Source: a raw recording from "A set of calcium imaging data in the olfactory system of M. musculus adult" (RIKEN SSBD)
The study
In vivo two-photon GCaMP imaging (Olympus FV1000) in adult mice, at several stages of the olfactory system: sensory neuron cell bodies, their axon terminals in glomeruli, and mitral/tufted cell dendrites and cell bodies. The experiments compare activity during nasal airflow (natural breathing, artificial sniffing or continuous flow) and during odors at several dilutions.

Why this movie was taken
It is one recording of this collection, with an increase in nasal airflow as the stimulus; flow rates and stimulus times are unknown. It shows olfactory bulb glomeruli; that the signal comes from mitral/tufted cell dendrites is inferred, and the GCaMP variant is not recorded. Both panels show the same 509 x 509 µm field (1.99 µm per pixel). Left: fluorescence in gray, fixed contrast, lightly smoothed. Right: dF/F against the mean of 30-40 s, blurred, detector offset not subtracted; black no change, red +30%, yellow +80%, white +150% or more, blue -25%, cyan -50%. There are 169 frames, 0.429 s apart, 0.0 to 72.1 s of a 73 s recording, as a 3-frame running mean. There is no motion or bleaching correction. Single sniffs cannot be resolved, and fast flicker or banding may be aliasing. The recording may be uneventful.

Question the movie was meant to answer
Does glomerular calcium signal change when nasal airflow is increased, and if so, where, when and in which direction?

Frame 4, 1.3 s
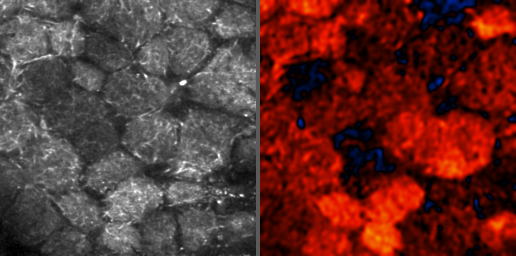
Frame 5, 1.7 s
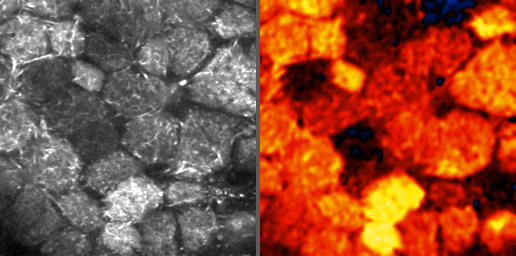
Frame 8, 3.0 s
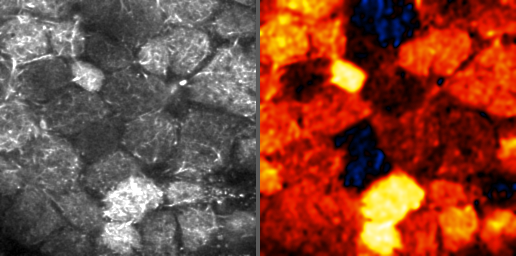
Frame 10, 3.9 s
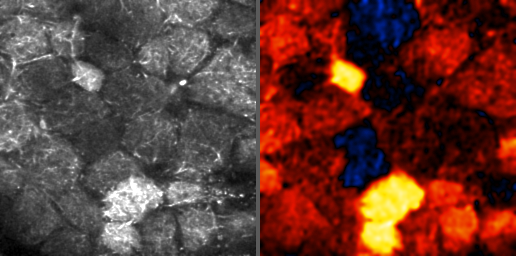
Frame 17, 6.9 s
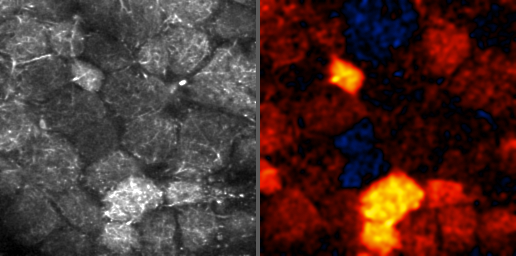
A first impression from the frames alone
The same glomeruli reverse sign between the first response and the probable airflow step. The two channels that were among the strongest and longest-lasting after 1.3 s (about 100% above reference) fall 10-20% below it during the 52-62 s response. The central glomerulus and the one above the lower pair do the opposite: weak or brief at first, then strong and sustained. More of the same input should rank channels alike. The reversal therefore suggests that a flow increment is coded differently from flow onset. Possible causes are receptor channels saturated or adapted by the baseline flow, or lateral inhibition that now outweighs direct drive. That the first response is flow onset is itself inferred. If it is instead a trace odor or another start-up event, the reversal means something simpler.

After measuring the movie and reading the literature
Three glomeruli dim when airflow probably increases
In one mouse, 3 of 26 smell-processing units that brightened when recording (probably with airflow) began dimmed during a later event that is probably an airflow increase, but an odor dimmed three different units in the same way, so this need not be a special code for airflow.

First, what could not be tested. There is one airflow trial, no flow log, no receptor-terminal imaging and no drug test, so neither the cause nor a repeat can be checked. The one control that exists, an odor recording of the same field, came out partly against a flow-specific code.

Seen: 24 of 26 glomeruli rise at about 1.3 s. During 52-62 s, 20 rise at the start and 3 that had risen at the opening fall in both windows against both baselines: the upper of the lower pair (second strongest at the opening, last at the step, -22%), the small one (-8 to -12%, late and weaker), and an un-named lower-left one (-21%). The central glomerulus and the one above the pair, 21st and 24th at the opening, rise by 110% and 78%. The reader's observation is therefore right for a few channels. It is not an inverted map (rho -0.06), and the strongest opener, the lower of the pair, does not reverse.

By the same rule 3 of 26 glomeruli also reverse with odor, and they are different ones; there the upper glomerulus rises. So suppression of a few tonic channels seems to follow either added stimulus, with the stimulus deciding which. This weakens the reader's claim that increment is coded differently from onset for flow in particular.

The opening response is nearly identical in both movies (r 0.99), and both fall together at about 71 s (r 0.86). The simplest reading, inferred, is background flow from about 1 to 71 s. Not all glomeruli return to their starting level: the small one ends 43% above frame 1 and the lower-left one 28% below. A puff of stale air at the start could still explain the slow decay in three channels.

The upper and small glomeruli stay above their 0-0.4 s level, so they lose tonic signal; only the lower-left goes below. Saturation or adaptation alone predicts no fall. Inhibition and reduced input both fit and were not separated.

Processing did not create the effect: signs hold in non-overlapping frames (small from the second on), with added offsets and in the right panel; drift is under 0.7 pixel. Sizes are less certain, since the display floor changes percentages. Against an extrapolated decay the small glomerulus is not significant and the upper recovers to -3% by 57-61 s, though that trend also misses the later level.

Nearest opened work: single M/T cells change in opposite directions with faster inhalation without odor (PMC6306510), and glomeruli commonly rise then fall with odor concentration (PMC11908152). What remains is onset-versus-increment reversal in 3 of 26 glomeruli in one trial. The likely source, Iwata et al. 2017, was not readable.

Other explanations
1. Generic suppression by any strong added input, not a flow code (about 50%; a reading of the main account, not exclusive). For: 3 of 26 also reverse with odor. Against: the glomeruli differ, so some specificity exists.
2. Less direct input, for example a background odorant diluted or its sorption changed by more flow (about 20%). For: the fall is mostly of tonic signal. Against: lower-left falls below its 0-0.4 s level. Needs receptor-terminal imaging; cannot be run.
3. Trace odor or stale air at the start drives the slow channels (about 25%, not exclusive). For: three glomeruli half-decay in 5-8 s, others checked in 0.4-0.9 s. Against: 24 of 26 respond, and a tonic part lasts to about 71 s.
4. Saturation or adaptation alone (under 10%): predicts no change, not a fall.
5. Bleaching or opening decay (under 3%): the fall is a step, and the upper and lower-left recover after 62 s.
6. Drift, focus, running mean, smoothing or display (under 3%): drift under 0.7 px; independent frames and added offsets keep the signs; neighbours move oppositely.
7. The 52-62 s event is not the airflow increase (about 5%): no log; it is the only such event and matches the odor window.

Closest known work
PMC6306510 (2018; opened), nearest: without applied odor, some M/T cells depolarise and others hyperpolarise as inhalation gets faster (putative tufted excited, putative mitral inhibited). Same: opposite signs with stronger inhalation. Differs: single cells in awake mice, natural sniffs, no onset-versus-increment comparison.
PMC11908152 (2025; opened): 39% of 915 M/T glomerulus-odor responses rise then fall with concentration, modelled by lateral inhibition. Same: sensitive channels drop as stimulus grows. Differs: odor.
PMC3027679 (2011; opened): deodorised flow rate changes rat M/T activity and pattern. Differs: no glomerular map.
PMC13116878 (2026; opened): basal glomerular activity depends partly on nasal airflow. Differs: no increment.
What is left as new: the same glomerulus, up at probable flow onset and down at a probable increment, in 3 of 26 glomeruli, one trial.
PMC6597857, PMC4219419, PMC6367436: seen in search, not opened.

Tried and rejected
- Field-wide inversion: not found (rho -0.06). The same statistic finds the onset match between movies (r 0.99) and a step/after-step anticorrelation (rho -0.67).
- Reversal restricted to airflow: rejected, odor 3 of 26 too.
- Reversal of the lower of the pair: rejected (+12%, -5%).
- Fall of the named glomeruli below their 0-0.4 s level: not found.
- Three-frame running mean: using every third frame, upper -10 to -22% in 7 of 7 frames; lower-left down in 6 of 7; small down in 6 of 7 (first +4%).
- Display floor: adding 5 or 10 units keeps signs and step ranks; falls shrink to -17% (upper), -5% (small), -15% (lower-left).
- Right panel, approximate decode: upper -7 to -20%, small -4 to -9/-11%, lower-left +3 to -10%.
- Sniff rhythm: spectra uninformative at this frame rate.

